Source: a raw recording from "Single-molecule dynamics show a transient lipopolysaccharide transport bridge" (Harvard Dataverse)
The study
The authors label one subunit of the machine (LptA, B, C, D or E) in bacteria, inferred to be live Escherichia coli, and film single molecules by TIRF, which lights only the cell side next to the coverslip. These proteins carry LPS from the inner to the outer membrane.

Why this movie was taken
It is one of several repeats comparing labelled LptC, the inner-membrane-anchored subunit, with and without arabinose induction of LptC(G153R), a mutant with disrupted LptA binding. This is an uninduced control. Yellow to white: labelled LptC ("JF dye" in the file name; tag and exact dye unknown). Blue: cell bodies from one inverted phase-contrast still taken about 20 s earlier, repeated in every frame, so it cannot show change and may be offset. No stimulus. 150 frames, 0.10 s apart, 0 to 15.2 s, the start of a 51 s recording; 30.7 µm crop, 0.080 µm per pixel. Smoothed, static background subtracted, fixed contrast with saturation; no bleach or drift correction. Spots may vanish by bleaching, blinking or leaving the lit zone; some may be dye on glass.

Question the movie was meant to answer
Without induction of the mutant, where are the LptC spots, how does each behave from frame to frame, and do spots differ from one another?

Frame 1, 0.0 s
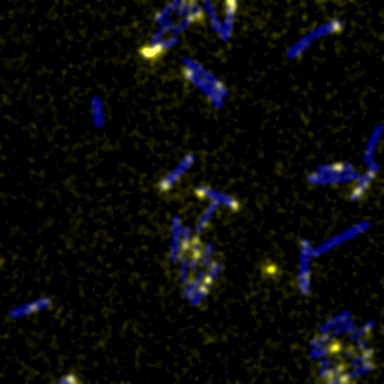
These rod-shaped bacteria, probably E. coli, build the outer leaflet of their outer membrane from LPS made at the inner membrane. In the known mechanism, the ATPase LptB with LptF and LptG extracts LPS and passes it to LptC, which is held in the inner membrane by a single helix. LptC's periplasmic domain hands LPS to LptA, whose folds stack into a bridge reaching LptD/E in the outer membrane. A bridged LptC should therefore move little, because outer-membrane proteins barely diffuse, whereas an unbridged one should wander in the inner membrane. The movie probes that difference, here without the LptA-binding mutant G153R, so bridging should be intact.

At the start, labelled LptC appears as discrete spots on many cells: some at or near the poles of isolated rods, others along cell bodies within the microcolonies. Several rods show little or no signal, so few labelled molecules are detectable in them. Spots differ in brightness; the very bright, elongated patch at the tip of the upper cluster probably contains several fluorophores. A bright spot lying well away from any cell is probably dye on glass, a useful reference for immobility. One frame cannot show which LptC molecules are bridged, and polar positions remain tentative because the cell outlines may be offset.

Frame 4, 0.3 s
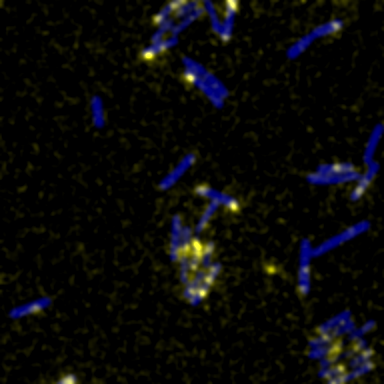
Labelled LptC already behaves in more than one way within 0.3 s, as expected if some molecules are anchored and others move in the inner membrane. On the T-shaped pair's crossbar cell, signal stays at both poles although its brightness and shape change between frames. In the lower central microcolony, one spot on the side facing the off-cell dye stays within about 0.15 µm in all four frames. Persistence fits bridged LptC, but a curved pole can make a moving molecule look confined, and dye stuck beneath a cell would also stay still.

Elsewhere in the central microcolony the spots rearrange almost every frame, probably because unbridged LptC moves about, though overlapping molecules and blinking prevent secure tracking. The two-cell bundle below the upper cluster dims at 0.1 s, and one of its spots returns by 0.2 s while its partner farther along does not. The small rod above the T weakens at 0.1 s and loses its polar signal by 0.2 s, and the elongated patch on the upper cluster shrinks to one compact spot. Bleaching, blinking or diffusion could explain each loss. The off-cell spot dims without moving, so dimming alone says nothing about LptC release.

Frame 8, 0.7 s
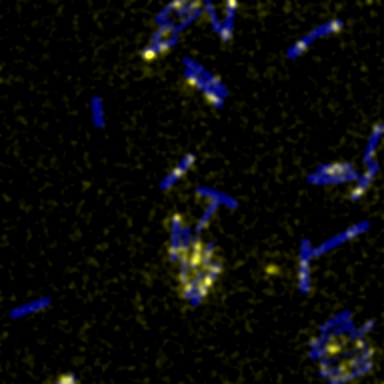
Labelled LptC continues to split into stationary and changeable signals, and the T-shaped pair's crossbar cell now looks less anchored than I suggested. Its signal fades at one pole by 0.5 s. The other polar spot shifts inward by roughly 0.4 µm by 0.6 s, then disappears by 0.7 s. If this is one molecule, that step fits LptC diffusing in the inner membrane better than an LptA bridge to the outer membrane, though a second molecule appearing could mimic it.

The small rod above the T regains signal, near midcell from 0.5 s and also at one pole by 0.7 s. Its earlier loss therefore need not mean that all its dye had bleached; LptC may have re-entered the lit zone or recovered from blinking.

By contrast, three signals hold their places from the start: the side spot in the lower central microcolony, the bright spot at the upper cluster's tip, and a much dimmer spot near the lower end of the T's stem. All are candidates for bridged LptC, though polar confinement, several fluorophores or stuck dye remain possible. The off-cell spot brightens and dims in place, so brightness alone still cannot report LptC binding.

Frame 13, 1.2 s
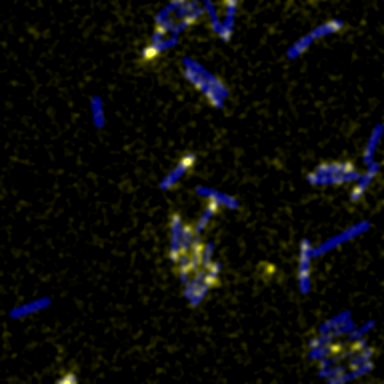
Labelled LptC now gives a possible case of mobile molecules becoming confined. On the small rod above the T, the midcell and polar signals at 0.7 s give way to shifting, drawn-out signal in the polar half, which becomes a bright, compact polar spot by 1.1-1.2 s. One LptC may have slowed, perhaps by joining an LptA bridge, so its light no longer spreads over its path during each exposure. Two molecules meeting at the pole, or recovery from blinking, fit too.

The T's crossbar cell regains LptC signal at 0.8 s, so its earlier loss was not complete bleaching. The signal changes shape, then appears at the top of the stem by 1.2 s. LptC cannot cross between separate cells, so this is probably another molecule, or offset outlines.

In the two-cell bundle, the persistent spots fade one after the other, weakening the case for lasting anchorage there. The upper cluster's tip spot still holds.

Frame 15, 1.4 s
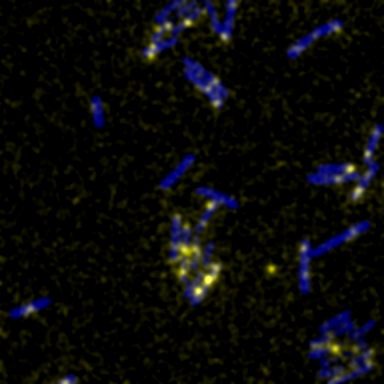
The small rod above the T now argues against lasting LptC confinement. Its compact polar spot dims at 1.3 s as another appears at the opposite pole, and both are gone by 1.4 s. The two are lit together about 2.5 µm apart, so the second spot is a different LptC molecule. My suggestion of capture by an LptA bridge is therefore weaker: any pause was brief, or ended by bleaching or blinking.

At the upper cluster's tip, the bright signal drops over about 0.2 s to a weaker, less compact remnant at the same place. This fits several fluorophores, some going dark or moving away, rather than one bridged LptC.

The steadier candidate is the side spot in the lower central microcolony. It has kept its place within about 0.2 µm since 0.0 s, flares at 1.3 s and stays put, while another spot brightens about 1.2 µm away. Bridged LptC would behave this way, and the flare suggests that a second fluorophore joined it briefly.

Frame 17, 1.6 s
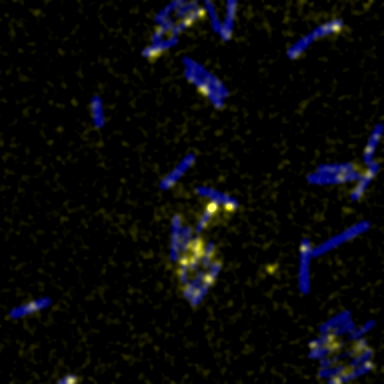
Labelled LptC now gives better candidates for anchored molecules, on the T-shaped pair. The stem's upper end keeps its spot within about 0.2 µm from 1.4 to 1.6 s while it brightens to saturation. A second spot appears faintly near one crossbar pole at 1.5 s and is bright by 1.6 s, about 1.4 µm away. LptC slowing on an LptA bridge would concentrate its light this way, but blinking or extra fluorophores arriving would too, and the off-cell spot also flickers while fixed.

In the lower central microcolony, the two candidates now differ: one holds its site though dimmer, while the other fades nearly in place. That fading looks more like a dye change than LptC diffusing away, but does not exclude it.

The upper cluster's tip brightens again at 1.5 s, then becomes dimmer and elongated, so its earlier drop was not simply permanent bleaching; LptC probably moves or blinks there.

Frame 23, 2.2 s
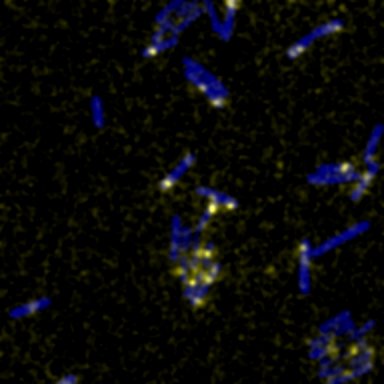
LptC now sorts more clearly into molecules that stay put and molecules that do not. In the lower central microcolony, the side spot stays within about 0.15 µm through every frame from 1.6 to 2.2 s, so it has now held since the first frame. A single-helix protein free in the inner membrane would probably wander several tenths of a micrometre in far less time. In other work, an inner-membrane protein tethered to outer-membrane proteins loses its mobility (PMC5852019), so this is the strongest case yet for LptC held by an LptA bridge, although dye stuck beneath the cell would look the same. A polar spot at this microcolony's far tip also persists from 1.7 s.

The T's two bright spots last as well. The one on the crossbar dims by 2.0 s and recovers in place, consistent with blinking. The one at the stem's top changes shape and shifts by up to 0.3 µm, so it may be several molecules or LptC confined by the pole. The dim spot near the stem's lower end, by contrast, has not moved since 0.0 s.

In the small rod, the brighter signal switches from one pole to the other between 2.0 and 2.1 s. Both poles are lit at once, so different molecules contribute.

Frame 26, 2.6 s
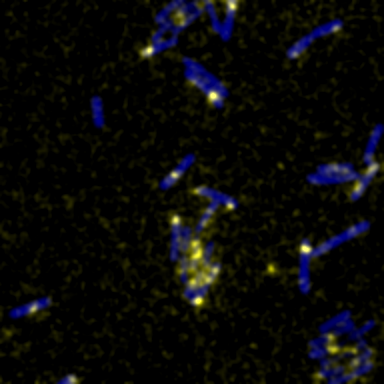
LptC on the T-shaped pair now separates into a lasting and a short-lived stop. The crossbar spot stays within about 0.1 µm through 2.6 s, roughly a second in all, so it joins the better candidates for LptC bridged through LptA. The spot at the stem's top dims at 2.3 s, appears about 0.4 µm down the stem at 2.4 s, then becomes a faint streak. LptC may have left a bridge, or a pole that merely confined it, and begun diffusing in the inner membrane. Bleaching of one molecule beside another moving one would look similar.

In the lower central microcolony, the side spot keeps both its site and its brightness. The far-tip spot brightens at 2.3 s and then holds. So does the polar spot on the upright rod to the side, which has been lit at the same place since about 1.5 s and brightens at 2.3 s. Their long stays favour anchorage, though polar curvature and several fluorophores remain possible. In the small rod, the polar signal shifts inward through intermediate positions and reaches midcell, about 1 µm away, by 2.5 s, which fits one LptC diffusing along the cell, although it fades on the way.

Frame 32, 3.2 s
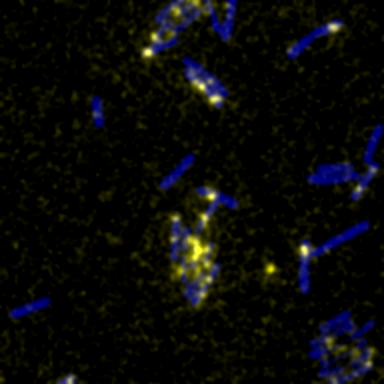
Two candidates for bridged LptC end here while others outlast them. On the T-shaped pair, the crossbar's polar spot holds to 2.8 s, then loses most of its light within 0.1 s and is gone by about 3.1 s, a hold of about 1.2 s. The spot at the lower central microcolony's far tip stays bright through 2.7 s and is lost by 3.0 s, possibly shifting inward at 2.9 s. LptC could have left its LptA bridge and begun diffusing, but bleaching or blinking fits equally well, so these are not measured bridge lifetimes. The side spot in the same microcolony and the dim spot low on the T's stem have meanwhile kept their places for more than 3 s.

A new spot forms where the crossbar meets the stem at 2.9 s and settles within about 0.1 µm to 3.2 s. It lies about 1.2 µm from the opposite-pole spot seen at 2.7 s, so it is probably a different LptC molecule stopping there. On the stem, signal also pauses midway from 2.8 s.

The upright rod touching the slanting rod keeps its polar signal within about 0.15 µm, but the signal repeatedly lengthens along the cell, suggesting local LptC movement or several molecules rather than one rigid anchor.

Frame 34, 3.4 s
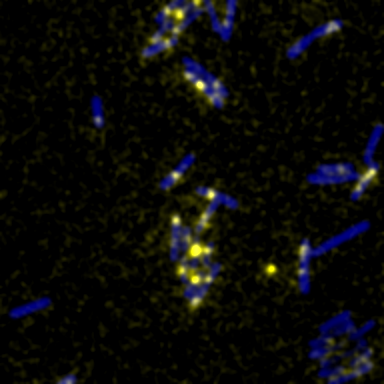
Labelled LptC in the central microcolony goes from a blurred, changing signal to compact spots, as expected if some molecules slow or stop. An irregular bright patch shrinks by 3.4 s to one saturated spot, probably several fluorophores, and about 2.3 µm away another brightens within 0.2 µm of where it was at 3.3 s. Capture by LptA bridges could do this, but the off-cell spot also brightens, so blinking or a slight focus change remains possible. The microcolony's side spot is unchanged.

On the T, the crossbar spot near the junction keeps its site, now for about 0.5 s, making it a better anchoring candidate. The stem spot beside it holds midway to 3.3 s, then looks stretched along the cell at 3.4 s. At least part of that stretch is the dim, fixed spot about 0.6 µm farther down the stem, so it is weak evidence that LptC is diffusing. LptC on the cell touching the right-hand bundle also forms a streak.

The upper cluster's tip spot vanishes at 3.4 s without a traceable path, so release and dye loss cannot be separated.

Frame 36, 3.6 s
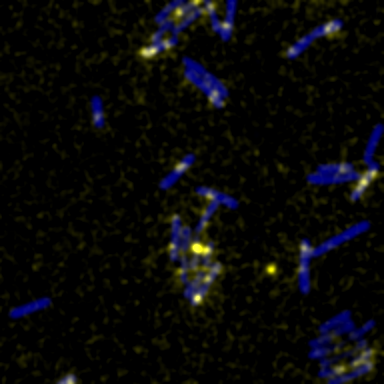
Labelled LptC mostly looks mobile or transiently held here, against one fixed side spot. In the lower central microcolony, the compact spot I suggested might be newly bridged spreads into a faint patch at 3.5 s and is gone by 3.6 s. Spreading before loss fits LptC resuming diffusion better than simple bleaching, though overlapping molecules could mimic it. The microcolony's brightest spot stays, shifting about 0.2-0.3 µm as its neighbour brightens, so it is probably several fluorophores.

The small rod above the T gives the clearest sign of free movement: its spot shifts in two steps of about 0.4 µm toward the far pole, as one LptC diffusing in the inner membrane might, although blinking between molecules remains possible.

On the T, the crossbar spot dims by nearly half but is still visible close to its site at 3.6 s, after about 0.7 s, so its stop has not clearly ended. The upper cluster's tip relights by 3.6 s, so its loss at 3.4 s did not mean all LptC there had bleached or left for good.

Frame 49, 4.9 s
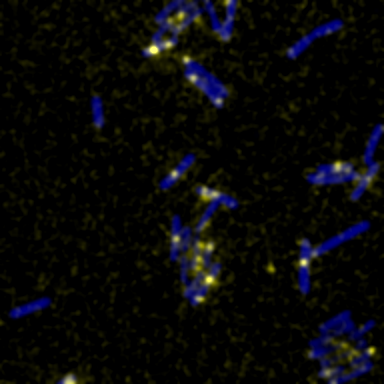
The sharpest contrast so far lies between LptC held for seconds and LptC that travels along its cell. In the lower central microcolony, the side spot keeps its site within about 0.15 µm through 4.9 s, even as it changes brightness, so it has now held for the whole movie. That fits LptC bridged through LptA, although dye stuck beneath the cell or successive molecules would look alike. The microcolony's brightest spot instead breaks into a shifting patch after 4.0 s, supporting several mobile fluorophores.

In the small rod, LptC signal moves about 1.4 µm from midcell to one pole by 3.9 s and back to midcell by 4.7 s, in steps of up to 0.5 µm. If this is one molecule, it explores the inner membrane with a diffusion coefficient of roughly 0.3-0.5 µm² per second, far too mobile for a bridge.

On the T, a signal near the junction, lit at 4.0 s and again from 4.3 to 4.5 s, shifts about 0.4 µm by 4.7 s, then spreads along the crossbar, which fits LptC moving in the inner membrane better than bleaching. The stem's moving signal settles on the dim fixed spot at 3.7 s, then drops at 4.4 s to that spot's earlier level, so one LptC was lost and the fixed one stayed. The upright rod's polar spot, in place since about 1.5 s, is gone by 4.3 s. The off-cell spot also fades without moving, so such losses need no release.

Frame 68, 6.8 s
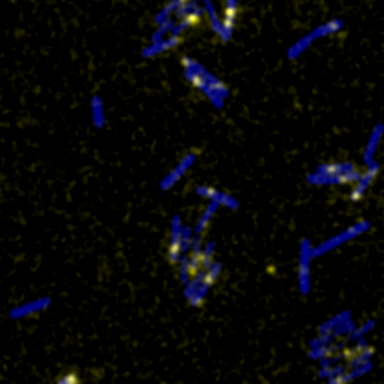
One LptC site now outlasts all other bright holds, whereas most signals move or turn over within about a second. The side spot in the lower central microcolony stays within about 0.2 µm from 4.9 to 6.8 s, nearly 7 s since the start. This strengthens the case for LptC bridged through LptA. However, the spot is drawn out at 5.2 s and saturated at 6.5 s, suggesting that additional or successive molecules contribute, and stuck dye remains possible. The dim spot low on the T's stem has held equally long.

On the T, the spread crossbar signal gathers into a saturated spot at 5.0-5.7 s and dims. Signal then lies about 0.6 µm nearer the junction at 6.2 s and past it, about 1.3 µm away, by 6.3 s. LptC may have paused there and then diffused, but several fluorophores were probably involved. A new spot at the end of the two-cell bundle, lit just before this stretch, stays within about 0.1 µm to 5.7 s and then goes dark.

On the upright rod, a polar spot replaces a midcell one about 1.4 µm away. Both are lit at 5.0 s, so they are different molecules, and several points follow. The upper cluster's tip signal steps about 0.7 µm inward between 5.1 and 5.4 s, toward a separate site about 1.4 µm from the tip that stays lit to 6.2 s. LptC diffusing inward from the tip would do this.

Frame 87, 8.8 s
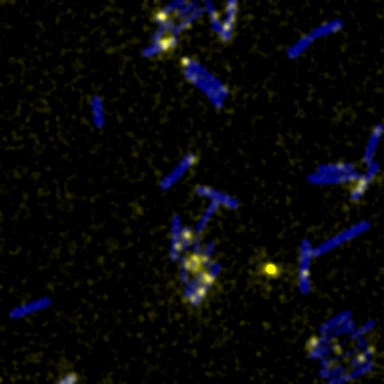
The longest LptC hold continues, a dim one ends, and new ones begin. The side spot in the lower central microcolony stays within about 0.25 µm from 6.8 to 8.8 s, flaring to saturation at 7.1 s. Its neighbour, about 1 µm away, is bright at 7.8 s, missing at 8.2 s, and back at the same place at 8.5 and 8.8 s. Blinking of LptC held by an LptA bridge would do this; successive molecules or stuck dye also could. From 8.2-8.3 s, two more spots settle within about 0.15 µm, one in the middle of the central microcolony and one at the end of the two-cell bundle, where a spot also held at 4.9-5.7 s.

On the T, signal slides about 1 µm down the stem between 7.3 and 7.6 s, as mobile LptC might. The dim spot low on that stem, fixed since the start, disappears within about 0.2 s around 7.7 s. Its steady level and abrupt end fit bleaching of one held fluorophore, whether bridged LptC or stuck dye. The crossbar signal spreads toward the pole by 8.2 s, then splits, and most is lost by 8.8 s, which fits mobile LptC, though several molecules probably contribute.

The off-cell spot jumps to lasting saturation in place at about 8.0 s, while total signal in the cells rises only about a tenth. A large focus change is therefore unlikely, and brightening alone cannot signal LptC capture.

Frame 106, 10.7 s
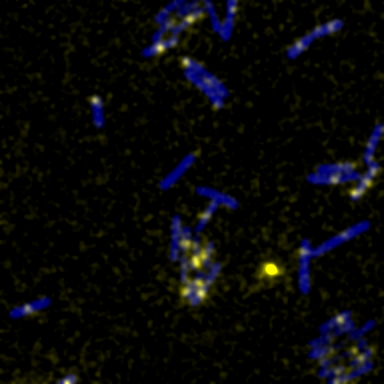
The longest-held LptC signal ends while other holds continue. In the lower central microcolony, the side spot keeps its site to 9.9 s, flickers around 10.1 s and is gone by about 10.4 s, having stayed within about 0.25 µm for some 10 s. It does not jump to a clear new site, so release from an LptA bridge, bleaching or blinking all fit. The spot in the middle of the central microcolony, lit since 8.2 s, keeps its site instead.

The two-cell bundle also offers a steady candidate: the spot at its end nearest the upper cluster stays within about 0.1 µm from 8.8 to 10.7 s. Bridged LptC would do this, but the spot sits at the cell edge and could be dye on glass. A weaker signal lasts at the bundle's other end from 9.2 to about 10.4 s. The short isolated rod, mostly dark before, shows one polar spot that holds for about 0.9 s, steps 0.4 µm at 10.0 s, holds again and is lost within 0.1 s after 10.6 s. This fits a single LptC that stops twice and then bleaches or blinks.

By contrast, the bright signal just inside the upper cluster's tip wanders over about 1 µm, while the off-cell spot stays fixed. That favours mobile LptC or alternating molecules over stage drift. The T's crossbar signal moves 1.8 µm toward the other pole between 9.5 and 9.6 s, probably too far for one diffusing LptC.

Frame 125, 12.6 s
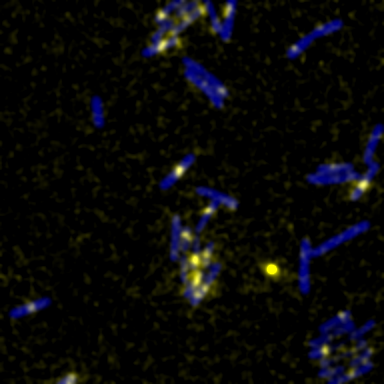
Labelled LptC shows one continuing long hold, while the bundle's anchoring candidate fails. In the central microcolony, the middle site lit since 8.2 s keeps its place from 10.7 to 12.6 s, over 4 s so far, though it dims at 12.3 s and recovers. LptC bridged through LptA would hold like this, but neighbouring spots within about 0.4 µm crowd it, sometimes outshining it, and successive molecules could look the same.

The spot at the two-cell bundle's end, held for nearly 3 s, saturates at 11.0 s, shifts about 0.3 µm and is lost by 11.2 s, then relights weakly near the same place at 11.9-12.0 s. A second molecule arriving, blinking or replacement is likely; a separate inward spot prevents any claim of release.

On the T, LptC signal moves along the crossbar from 11.0 s, becomes compact at one pole at 11.3-11.6 s, then fades, fitting a brief stop. The stem's signal shifts back and forth by about 0.7 µm without leaving, with two spots visible at 11.6 s, more like local confinement of mobile LptC than a rigid bridge.

The small rod, mostly dark before 12.2 s, gains a midcell spot that holds to 12.6 s, so stops are not only polar.

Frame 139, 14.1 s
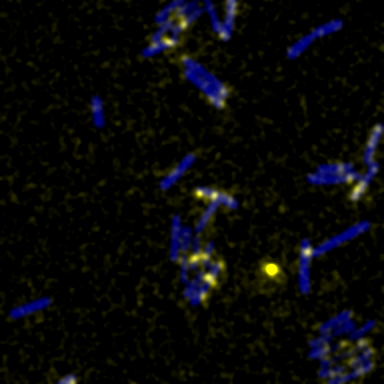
One LptC hold continues, while LptC elsewhere looks mobile or briefly paused. In the central microcolony, the middle site stays within about 0.25 µm throughout, weakens at 13.6 s and brightens again in place by 13.8 s, nearly 6 s after it first lit. A second spot beside it at 13.8-14.1 s makes the signal look paired and drawn out. LptC held through an LptA bridge with a mobile neighbour fits; so would stuck dye or successive molecules. The side site that went dark at about 10.4 s relights within about 0.2 µm of its old place at 13.9 s, so that location may be used again by LptC, or its dye had only blinked.

The upright rod touching the slanting rod, dark at 12.6 s, shows LptC along its far half at 12.9 s, then at several points. A compact spot at the junction-side pole at 13.6 s is replaced by one about 0.5 µm inward at 14.1 s. This suggests mobile LptC, probably several molecules.

On the T's crossbar, signal switches poles; the new polar spot holds from 13.7 to 14.1 s, and at 14.0 s two more spots are lit along the same cell, so at least three molecules are present. The small rod's midcell spot leaves by steps, reaching about 1.1 µm toward one pole by 13.6 s, as LptC resuming diffusion would.

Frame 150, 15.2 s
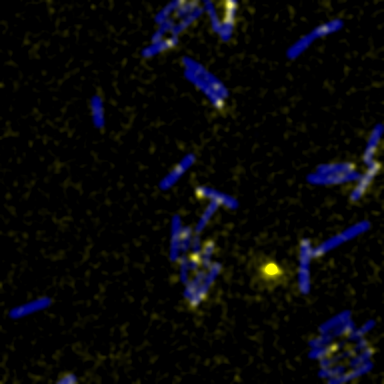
LptC again shows one persistent site among molecules that pause and redistribute. In the central microcolony, the middle site stays within about 0.15 µm to 15.2 s, drawn out only briefly at 14.7 s. It has now been lit at the same place since 8.2 s, about 7 s, and has not ended when this stretch stops. LptC held through LptA could do this, with a mobile neighbour causing the brief elongation, though stuck dye or successive molecules remain possible. On this microcolony's side facing the off-cell dye, the relit side site is bright near its old position at 14.2 and 14.7 s, shifting by up to 0.4 µm between them, stretches at 14.8 s and is lost by 15.2 s. This looser behaviour is more like LptC pausing and resuming diffusion than the earlier rigid hold, although several molecules may overlap.

On the T's crossbar, the polar spot gives way to one near the junction at 14.5 s, which spreads and dims before the same pole relights at 15.1 s. Returning LptC, blinking or a second molecule all fit. On the upright rod, LptC's compact signal spreads along the cell and weakens, again favouring mobility.

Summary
LptC is anchored in the inner membrane by one helix and, in the known mechanism, passes LPS to LptA, whose bridge reaches LptD/E in the outer membrane. A bridged LptC should stay nearly still, as another inner-membrane protein does once it is tethered to outer-membrane proteins (PMC5852019), while an unbridged one should wander. Over 15.2 s, labelled LptC showed both behaviours, with many signals holding briefly and then moving, spreading or vanishing. One side spot in the lower central microcolony kept its place from the first frame to about 10 s, and a site in the middle of the microcolony held from 8.2 s to the end. A dim spot low on the T's stem did not move until it vanished abruptly near 7.7 s. Shorter stops include the T's crossbar pole (1.6-2.8 s) and the bundle's end (8.3-11.0 s). In the small rod, by contrast, LptC signal travelled from midcell to a pole and back between 3.3 and 4.7 s. Release from LptA could end such holds, but so could bleaching or blinking. The off-cell spot stayed fixed while changing brightness, so intensity alone does not report binding. The number of bright spots fell by about a third, mostly in the first 7 s, as bleaching would cause; I saw no clear shift between held and mobile LptC.

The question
The movie answers partly. LptC spots lie at poles, along cell bodies and in microcolonies, while some rods stay nearly dark (0.0, 3.4, 8.8 and 15.2 s). Spots do differ: a few stay within about 0.1-0.25 µm for one to ten seconds (0.0-9.9 s and 8.2-15.2 s in the central microcolony; 1.6-2.8 s on the T), whereas others step 0.3-0.5 µm per frame (3.4-4.7 s in the small rod). Only about 15% of detected spots belonged to stops of a second or more, though crowding and dye loss make this a rough figure. This fits a mixture of bridged and mobile LptC, but blinking and stuck dye prevent proof, and the holds are not bridge lifetimes. Two other uninduced recordings also show stops of at least 2 s (14 and 7, against 9 here) and two induced ones show fewer (3 and 4). That is the direction expected if G153R disrupts bridging, but the fields are too few, and too affected by stuck dye, to conclude it.

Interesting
First, some LptC sites go dark and relight in place, as in the lower microcolony at 7.8, 8.2 and 8.5 s, and at the long-held side site, which relit about 3.5 s after it ended. This could be blinking of one bridged molecule, or successive LptC molecules using a lasting LptA-LptD/E site. My confidence in the recurrence is moderate, in its cause low. Two-colour imaging with labelled LptD, with fixed cells to measure blinking, would help.

Second, LptC signal returns to the same pole of the T's crossbar at 0.0, 13.7-14.1 and 15.1-15.2 s. Poles could favour bridging, or their curvature could merely make mobile LptC look confined. I am unsure. Tracking in 3D and comparing with an inner-membrane protein that cannot bind LptA would separate these.

Third, neighbouring cells differ: the short isolated rod stays mostly dark, apart from one polar spot at about 8.9-10.6 s, while the central microcolony stays active. LptC copy number, dye entry or contact with the glass could vary. The difference is fairly clear, its cause unknown. Saturating the label and measuring whole-cell fluorescence with epi-illumination would test it.

